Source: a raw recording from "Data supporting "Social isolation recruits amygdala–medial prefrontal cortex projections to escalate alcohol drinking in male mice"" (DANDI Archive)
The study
The authors image neurons of the basolateral amygdala or medial prefrontal cortex in male mice, before or during social isolation, to ask how isolation and the amygdala-prefrontal pathway affect alcohol drinking and neural responses to alcohol and social contact.

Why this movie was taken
It is one of many recordings, not chosen for what it shows, and may be uneventful. Freely moving male mouse Cohort9-M4-1 (P82), before isolation, in trial 27 of 30 of a cued two-bottle session (15% alcohol versus water). One-photon miniscope imaging of the basolateral amygdala through a GRIN lens; GCaMP7f brightens when a neuron is active. Left: background-filtered fluorescence. Right: each pixel minus its 25th percentile in the clip, a difference, not dF/F. Clip 0 to 59.7 s, 200 frames about 0.3 s apart, each averaging 3 raw frames. A cue light at 9.8 s signals about a minute of access to both bottles. Water licks: 3, from 16.1 to 16.4 s; no alcohol licks recorded. No motion or bleaching correction, so shifts can mimic signal; 8-bit, apparently band-pass filtered; fixed contrast; possibly rotated or mirrored; scale not recorded.

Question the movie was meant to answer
Does activity of amygdala neurons change around the cue, the access period or licking, and in which cells?

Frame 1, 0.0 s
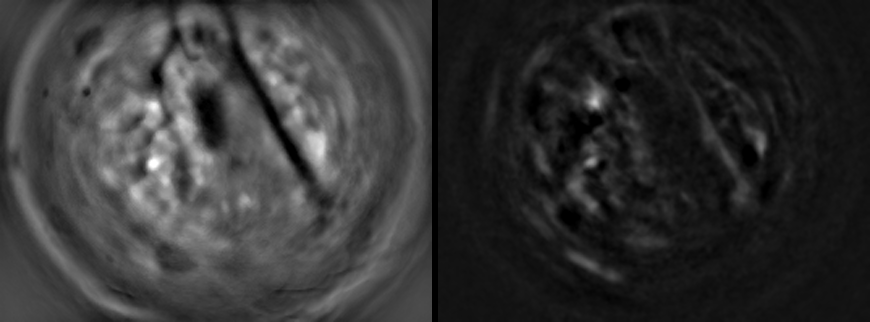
The basolateral amygdala here is a mostly glutamatergic network, restrained by local GABAergic interneurons, that attaches value to cues and outcomes and sends it on to prefrontal cortex and striatum. In other work, its principal cells fire sparsely, with different subsets responding to different cues or tastes. When a neuron fires, calcium enters through voltage-gated channels and GCaMP7f brightens, then fades over about a second to several seconds as calcium is cleared and released by the indicator, so brief bursts appear as smoother events. This trial tests whether the cue, access to alcohol and water, or the water licks recruit particular cells.

The labelled neurons lie mainly in a dense cluster on one side of a long blood vessel, with a smaller group across it; haemoglobin absorbs light, so the vessel and its branches look dark. Nearly ten seconds before the cue, the network is already unevenly active: one spot in the upper part of the main cluster stands well above its own low level, a compact one below it is weaker, and most of the tissue is near baseline. These are probably somata with spontaneous or behaviour-related calcium, blurred by out-of-focus neuropil. The tissue is displaced by a small fraction of a soma width, so the fainter paired bright and dark patches cannot be read as firing; a round, soma-sized dark spot may instead be a cell quieter now than it usually is.

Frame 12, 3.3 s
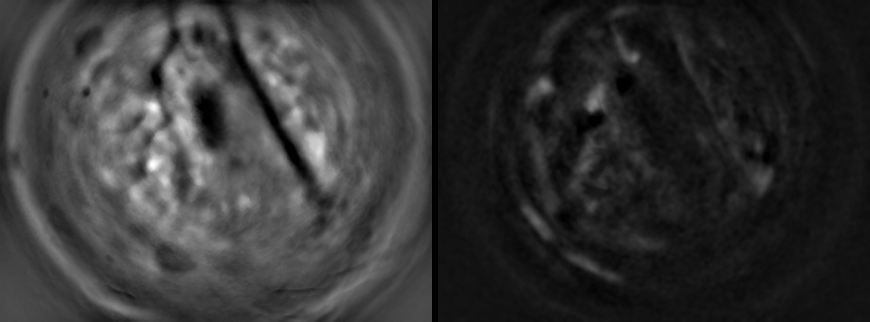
The amygdala network is changing which cells are active, one at a time, with no cue yet to drive it. At the outer edge of the main cluster, a neuron comes on: a round, soma-sized spot is faint at first, climbs until about 2 s and is still raised at 3.3 s, while the tissue is almost still. A climb that slow suggests repeated spikes adding calcium faster than it is cleared, rather than a single burst. Meanwhile the compact lower spot fades to about half, as expected if that cell stopped firing and pumps and exchangers removed its calcium. Such opposite, unsynchronised changes fit sparse ongoing activity and argue against a shared arousal signal.

The upper spot stays in place and dims only slightly, so it is probably a neuron, or a few overlapping ones, still holding calcium. The round dark spots near it also hold still, as cells quieter than usual would. The curved line that brightens beside the vessel branch follows a fine loop that looks dark when the line is absent. It is probably a capillary whose content of light-absorbing red cells changes, not a neuronal process.

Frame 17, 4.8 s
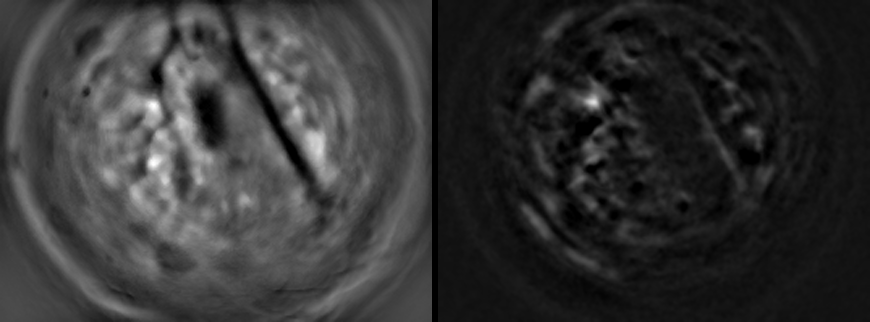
The tissue moves abruptly here, probably because the mouse moved its head or body, and nothing shows the amygdala network being recruited as a whole. Between 4.5 and 4.8 s, in a single step of less than a tenth of a soma width, paired bright and dark patches appear across both cell groups and the vessel gains a bright edge. Neurons firing together could brighten many cells, but would not lighten a vessel's edge or darken the side of each neighbour; a small shift of the brain against the lens does both.

The upper spot changes shape before this jolt: its lower side brightens from about 3.6 to 4.2 s, while the tissue moves slightly one way and then the other. A neuron there probably fired, although the extra brightness at 4.8 s itself may be displacement. The neuron at the outer edge stays raised but fades a little and blurs into a curved rim from 3.9 s. The curved line beside the vessel branch is gone by 3.6 s, too fast for GCaMP7f decay in a process, as expected if red cells refilled a capillary.

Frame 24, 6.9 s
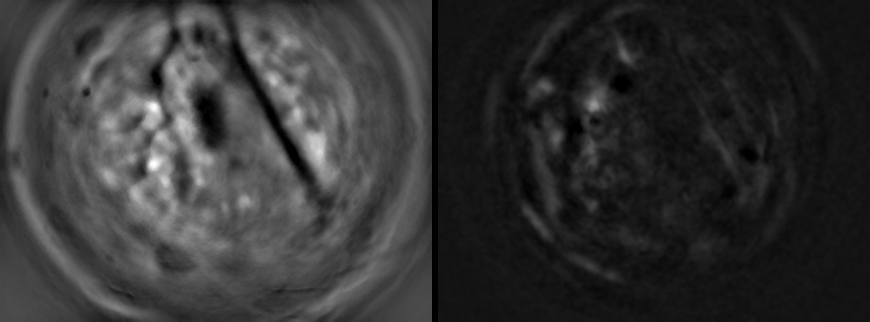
The brain tissue settles back after the jolt, leaving a few separate active neurons rather than a network-wide response. The paired patches in both cell groups fade together by about 6.0 s. GCaMP7f clearance takes at least that long, but it would dim active cells without refilling the dark patches beside them, so elastic return of the tissue fits better.

The upper spot outlasts this settling, dimming only modestly and becoming a rounded core with a soft halo. That fits a neuron with sustained calcium, surrounded by scattered light or active neuropil. The spot at the outer edge also persists, fading slowly as the neuron that came on at 2 s clears its calcium. Further down that edge a second compact source rises from about 5.4 s to 6.9 s while the tissue is relaxing, so another neuron has probably begun to fire.

The curved line beside the vessel branch flickers off and on between frames, although the tissue drifts smoothly, which again fits changing red-cell content in a capillary. Two round dark spots, one beside the upper spot and one across the vessel, also persist. The first stays when the shift is removed, so it is probably a quiet cell; the second is less certain.

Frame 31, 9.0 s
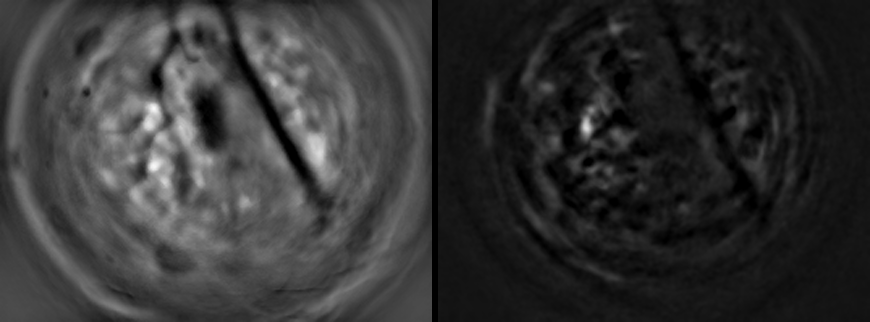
A neuron in the upper main cluster fires strongly before the cue, while the brain tissue shifts against the lens. As the core of the upper source slowly fades, a focus roughly one soma below it brightens without a break from about 6.6 s through 9.0 s. The shift is only a few hundredths of a soma width and the climb remains when it is subtracted, so repeated spiking explains the rise. A second soma-sized source, on the vessel side of the cluster, jumps up at 9.0 s. Both begin before the cue light at 9.8 s, so they reflect spontaneous activity or something the mouse was already doing.

Mixed bright and dark patches also appear in both cell groups at 7.5 s and strengthen from 8.4 s. These are mainly displacement, probably from a change of posture. By 9.0 s the long vessel has a dark border along much of its length: it has widened by several per cent with its centre in place, so dilation, more blood or a small change of depth is likelier than sideways sliding over tissue. Apart from the few active cells, nothing shows amygdala neurons firing together ahead of the cue.

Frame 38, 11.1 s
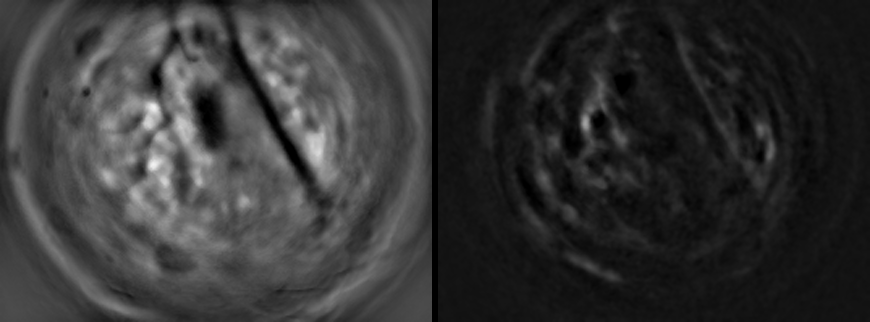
As the cue light comes on at 9.8 s, one neuron across the long vessel begins to gain calcium, but the amygdala network is not visibly recruited as a whole. This soma-sized source starts within about a frame of the cue, between 9.6 and 9.9 s, and climbs steadily through 11.1 s. The tissue moves back over these same seconds, yet the climb persists when that small shift is removed, so firing is likely. It may be a response to the light, or the onset may coincide with it by chance, since other cells came on unprompted before the cue. One trial cannot decide.

The two neurons that rose before the cue do the opposite. The bright focus in the main cluster peaks at about 9.3 to 9.6 s and then dims, and the source on its vessel side peaks by 9.6 s and fades, as calcium is cleared after their firing slows or stops. The light neither triggered nor visibly prolonged them. The long vessel narrows again after 9.3 s and shows a bright edge by 11.1 s, from this change of calibre or depth and from tissue movement. The mouse may be orienting to the light, though its behaviour is not shown.

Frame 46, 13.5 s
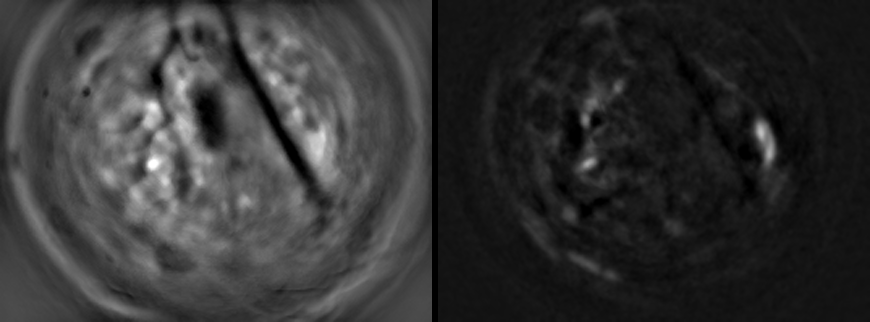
Several amygdala neurons are gaining calcium in the 4 s after the cue, before the first lick at 16.1 s. Across the vessel, the source that began near the cue climbs continuously to about 13.5 s, and a second soma beside it starts to rise at about 13.2 s, which lengthens the bright crescent beyond one cell. The climb runs straight through the tissue's shift at 12.6 to 13.2 s while many paired patches fade, so firing explains it better than displacement.

In the main cluster, the compact lower cell that was fading at the start of the clip emerges from about 12.0 s and peaks by 13.5 s, and it also brightens in the filtered fluorescence. A neuron in the upper cluster, until now a round dark spot, turns bright from about 11.4 s, which shows that the dark spot was a quiet cell.

Anticipation or approach to the bottles could drive these neurons, but one trial cannot separate that from spontaneous activity, and their onsets are spread over seconds rather than tied to the light. Most other cells show no matching rise.

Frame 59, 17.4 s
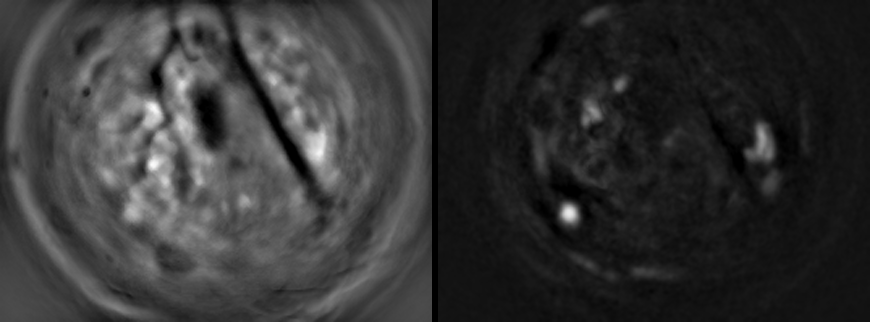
One neuron at the lower outer edge of the main cluster is firing for seconds across the licks, and another begins just as the mouse licks. The first, a round, soma-sized spot, starts to climb at about 13.4 s and brightens steadily through 17.4 s. Such a climb suggests repeated spiking that adds calcium faster than it is cleared. It begins nearly 3 s before the first lick at 16.1 s and shows no step at the licks, so they did not start it; approach, anticipation or spontaneous activity could have.

An upper cell of the main cluster behaves differently. It is flat until the licks end at 16.4 s, then rises within one frame, at 16.5 s, to a peak near 17.7 s. The rise stays soma-sized when the small tissue shift is removed, so this is a real calcium event and a candidate response to licking or water, although one event could match by chance.

The compact cell active at 13.5 s fades by 16.2 s as its calcium is cleared. Across the vessel, the second soma peaks at about 15.6 s and both then dim. The long vessel broadens by about a tenth at 15.6 s without moving sideways, so its dark border reflects dilation, blood content or depth. No network-wide response to licking is visible.

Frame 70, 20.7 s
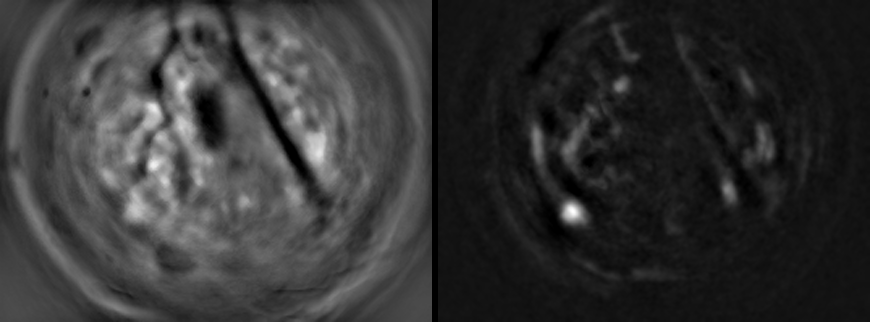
The neuron at the lower outer edge of the main cluster is still firing more than 4 s after the last recorded lick. Its soma-sized spot grows by about a third between 17.4 and 20.7 s, and a cell that had stopped could only fade, so spikes are still adding calcium. A smaller upper spot holds roughly steady, so that neuron is probably also still active at a low rate.

The upper cell that rose at the licks falls to about a third of its peak by 20.7 s, so its event was brief. A different source, further down toward the outer edge, rises from about 18.3 s and together they make a curved band that looks like one reshaped patch.

The sources across the vessel dim together as calcium is cleared. A new focus near the vessel's lower end, on the main-cluster side, rises from about 19.2 s to 20.7 s. It is soma-sized and its rise remains when tissue movement is subtracted, so it is probably another neuron firing, although it lies close to a vessel whose width is changing. These cells start at different times, with no further licks to drive them.

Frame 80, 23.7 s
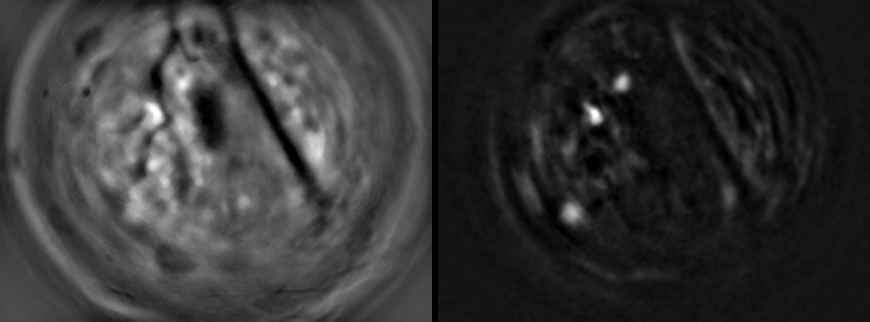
Activity in the main cluster passes from one neuron to others, about 5 to 7 s after the last lick. The lower outer neuron dims gradually from 20.7 s but stays well above its baseline. Its firing has slowed or stopped; a large calcium load can take several seconds to clear, so the fall alone cannot say which.

The upper neuron brightens from 20.7 s to about 22.8 s, then levels off and begins to fall. It keeps its compact shape and position while the tissue barely moves, so it is firing repeatedly.

A third focus, beside the vessel branch, appears by 21.9 s and grows through 23.7 s on a cell that also brightens in the filtered fluorescence. It is the same cell that rose at the licks, now twice as bright with no lick to explain it, so its earlier rise need not mean that it is tuned to licking. Its taper along the branch probably reflects the branch covering part of it. With cells changing in different directions, a shared response to access is unlikely.

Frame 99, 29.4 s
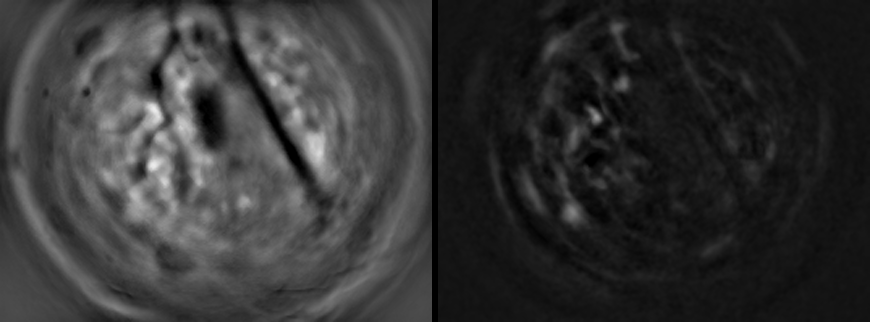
Three neurons in the main cluster are losing calcium together, while access to the bottles continues without further recorded licks. The upper neuron and the focus beside the vessel branch both fall smoothly, losing about two thirds in 6 to 7 s, and the lower outer neuron falls more slowly. Tapering spikes could stretch these declines: the branch-side cell fell faster, over about 3 s, after its smaller rise at the licks. But heavy calcium loads also clear more slowly (in other work GCaMP decay lengthens with more spikes, PMC12045362), so the fall does not show whether firing tapers or has stopped. Starting within about 3 s of one another, the three declines overlap simply because the cells were active together; a falling shared input is possible but not needed.

One brief exception interrupts the decline. The compact cell lower in the cluster flickers up between about 24 and 25 s and fades, probably after a short burst. The curved capillary line beside the branch returns by 28.5 s as the long vessel briefly darkens, a change in blood rather than neural recruitment.

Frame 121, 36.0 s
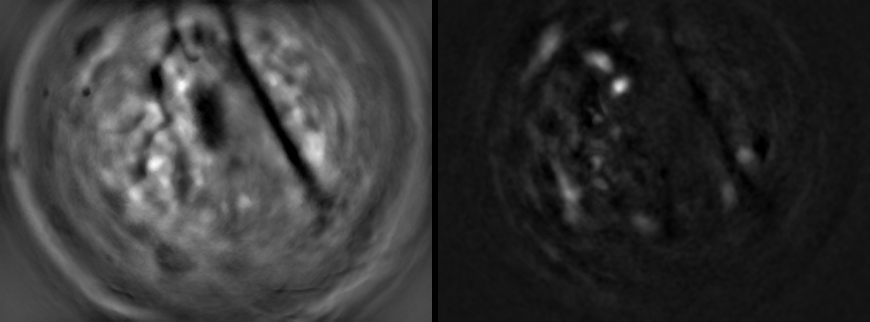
Several amygdala neurons become active close together in time, the most coordinated episode so far. The upper neuron, which had been fading, sinks to its faintest by about 32.7 s and then climbs to a compact, round peak at 36.0 s, though below its level at 22.8 s. Near 35.1 to 35.4 s at least four more sources start upward within about half a second: the elongated patch next to the upper neuron, a source just above the fading lower outer neuron, the compact cell in the middle of the cluster that had been dark, and one across the vessel. All are still climbing at 36.0 s.

The tissue shifts by only a few hundredths of a soma width as they rise, and the rises remain when that shift is removed, so firing is likely. The streak at the lower outer edge is therefore a second, newly active source beside the first cell rather than that cell being smeared. The spot near the vessel's lower end comes on earlier, from about 32.1 s, as a neuron of its own.

No licks are recorded here, so tasting is not the trigger. A common input or a change in the mouse's behaviour could link these cells, but so could chance among many cells firing irregularly.

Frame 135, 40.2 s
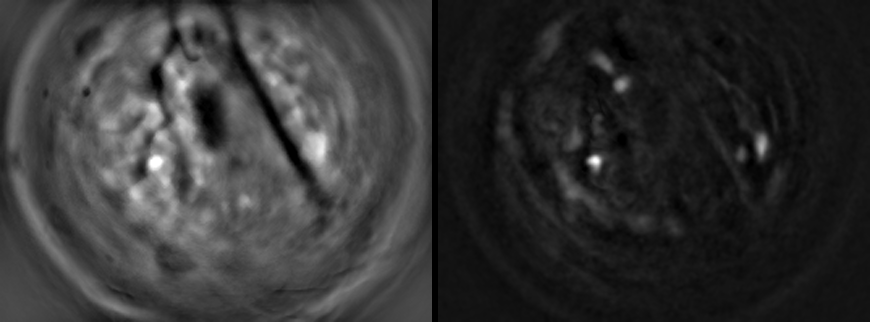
A neuron in the middle of the main cluster becomes strongly active as the upper neuron's signal declines. This central cell is not the one beside the vessel branch that rose at 23.7 s but lies two to three somata below it, where the compact lower spot was seen at 0.0 s and 13.5 s. It climbs from a faint spot at 36.0 s to a compact, soma-sized peak by about 38.7 to 39.6 s, and brightens clearly in the filtered fluorescence too. Most of the rise comes while the tissue is almost still, so repeated spiking is the likely cause.

The upper neuron, the elongated patch next to it and the streak at the lower outer edge dim together over about 4 s. Their firing has slowed or stopped; clearance of a large calcium load could account for the whole fall.

Across the vessel, one spot peaks at about 37.8 s and fades while a neighbouring dark patch fills from 37.5 s and turns bright by 40 s. These are probably two neurons firing in turn, the second in the crescent that was bright at 15 s. With no licks recorded, this turnover looks like sparse ongoing activity.

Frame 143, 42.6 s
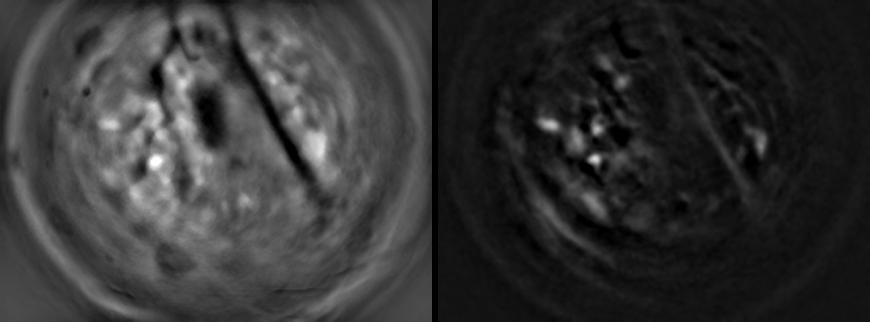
A neuron at the outer side of the main cluster starts firing as the central cell winds down, so activity keeps passing between cells. This outer source emerges by about 40 s and climbs through 42.6 s as a compact, slightly elongated spot that also brightens in the filtered fluorescence. Much of its rise comes while the tissue is nearly still, before 42 s, so repeated spiking fits better than displacement.

Several other sources brighten over the same 2 s: two between the outer and central neurons, and a broader patch lower in the cluster. The rise of these sources remains when tissue movement is subtracted, so they are probably neighbouring neurons, perhaps sharing input. The central neuron dims, losing much of its rise by 42.6 s, as if firing less, while the upper neuron keeps declining.

By 42.6 s the tissue is being pushed further: the vessel gains a bright edge and paired patches sharpen across both cell groups, so the last step in brightness is partly movement. No licks accompany these changes.

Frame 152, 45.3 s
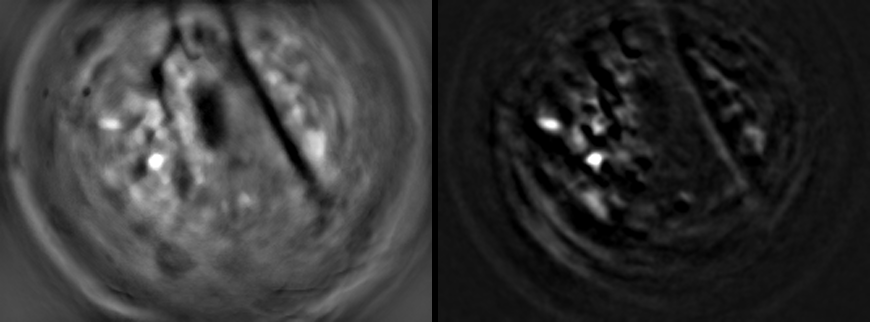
The outer and central neurons of the main cluster are driven harder while the tissue keeps shifting, and several neighbours join them, so many cells are now active at once rather than strictly handing over. The outer neuron climbs through this interval to about 45.3 s. The central neuron stops declining and rises again from about 43.2 s, so what came before was a lull; its core is already at the display ceiling, but its rim keeps brightening. Both stay bright when the paired patches ease at 44.1 s and through their return by 45.3 s, so repeated spiking explains them better than displacement, which may still add to their brightness.

Three more soma-sized sources start within about half a second, at 44.4 to 44.7 s: two on the vessel side of the cluster and one just inside the outer neuron. The last is the cell that fired before the cue. The shift disturbs the display here, but their rise remains once it is removed, which suggests shared input or movement-related drive. The two sources between the outer and central neurons stay raised to 45.3 s under the disturbance. Across the vessel, the source fragments with the shift. No licks accompany these rises.

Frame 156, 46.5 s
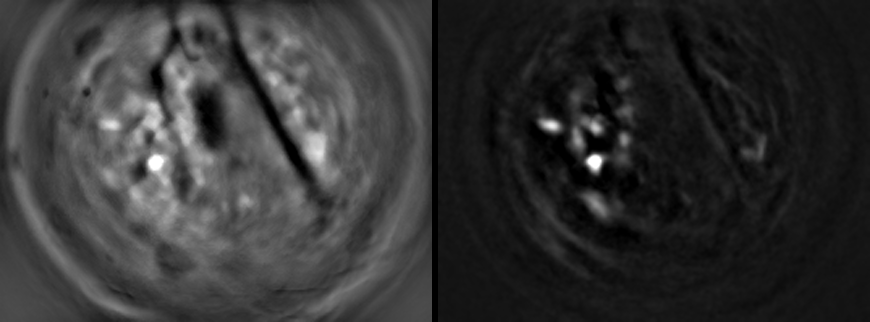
The brain tissue settles back toward its earlier position, and the amygdala activity left standing is a local group of about eight sources in the main cluster. The long vessel's bright edge holds through 45.9 s and is almost gone by 46.5 s, while most paired patches across the vessel collapse, leaving a thin crescent. Those signals were therefore mostly displacement.

The central neuron stays at the display ceiling and the outer neuron dims by about a fifth through this reversal, which further supports real calcium in both. The sources between them regain definition by 46.5 s as the surrounding disturbance eases, so they were active beneath it. The lower elongated patch also survives, slightly softer.

A small, compact focus on the vessel side of the central neuron, which began rising about a second earlier, peaks at about 46.2 s and stands out clearly by 46.5 s. It is probably another neuron firing, because it stays bright as the tissue returns. No licks accompany this; shared input or a behavioural state could keep this local group active.

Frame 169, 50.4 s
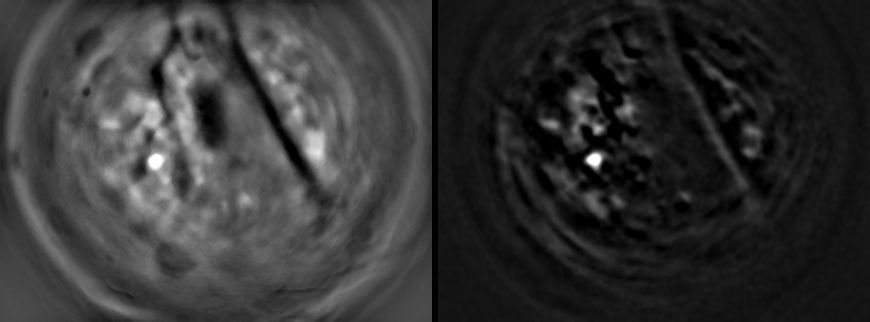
The central neuron keeps its calcium high while the outer neuron winds down. The first stays compact and very bright through 50.4 s in both views. The second dims steadily from 46.5 to 49.8 s, with no rebound when the tissue is nearly still at 49.2 s, so its firing has slowed or stopped; slow calcium clearance could produce the whole fall. The lower elongated patch also fades, but less clearly.

The focus that sharpened at 46.5 s weakens, and a neighbour one to two somata above it brightens between 47.4 and 48.6 s and remains distinct through 49.8 s. This is a second, larger event in a neuron that had already risen near 45 s, probably from a brief bout of firing, because it outlasts the small shift at 47.7 s and stays clear when the long vessel's edge is almost neutral. Across the vessel, the crescent becomes a compact spot over the same period, making some firing there plausible again.

From 50.1 s the tissue jolts by about a tenth of a soma width: paired patches break up both cell groups and the vessel's edge brightens, so this is not recruitment. No licks accompany these changes.

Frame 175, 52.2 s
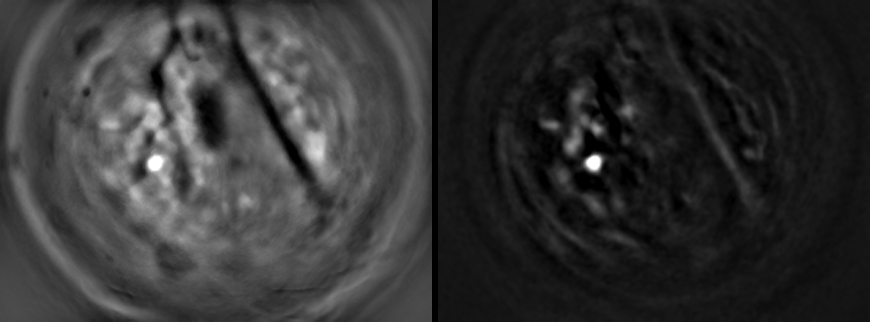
The central neuron keeps its calcium high while the brain tissue relaxes from the jolt, so its activity does not depend on the shift. Its soma stays compact and very bright through 52.2 s in both views. The core is clipped at the display ceiling, but the unclipped rim does not fall over these 1.8 s either, so continued spiking is likely.

The tissue stays displaced until about 51.0 s, then eases. Most patches across the vessel collapse into thin lines, and a bright-dark pair below the main cluster fades on both sides together, so these were mainly displacement. The long vessel's bright edge remains, so the return is incomplete.

Just above the central neuron, on its outer side, a soma-sized source strengthens steadily from about 50.7 s, first while the tissue is held displaced and then as it returns. A rise that ignores the shift is firing; this neuron had also been active near 20 s. The lower elongated patch keeps fading. No licks accompany these changes.

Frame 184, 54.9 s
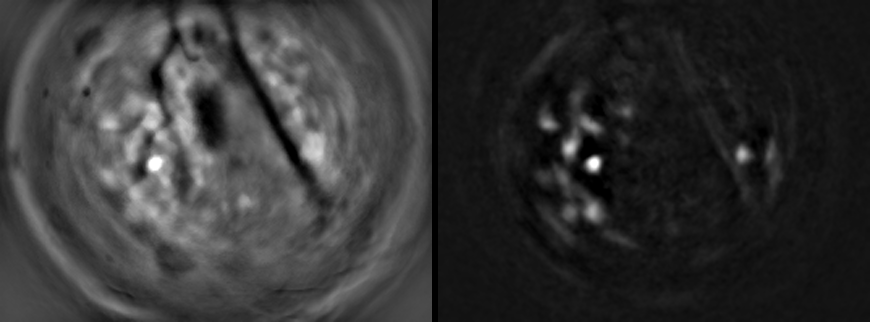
Several neurons now gain calcium as the central neuron winds down, so activity spreads to other cells on both sides of the vessel. The central soma is still very bright, but shrinks and dims by 54.6 to 54.9 s as its spiking slows. The neighbour just above it strengthens throughout, while the tissue is almost still, so it is firing.

Across the vessel, a compact spot rises from about 52.5 s and grows to 54.9 s. In the lower main cluster, a round spot starts about one soma beyond the fading elongated patch at roughly 53.5 s, joined by a fainter one, which is the lower outer neuron of the licking period becoming active again. Each keeps its shape and grows while the tissue moves by no more than a few hundredths of a soma width, so they are neurons gaining calcium. The dark gaps that sharpen beside them probably come from the spatial filtering around bright cells rather than from movement or inhibition.

At 54.6 to 54.9 s the upper cell that fired before the cue also begins to brighten again. No licks accompany these rises, so shared input or behavioural state remains possible.

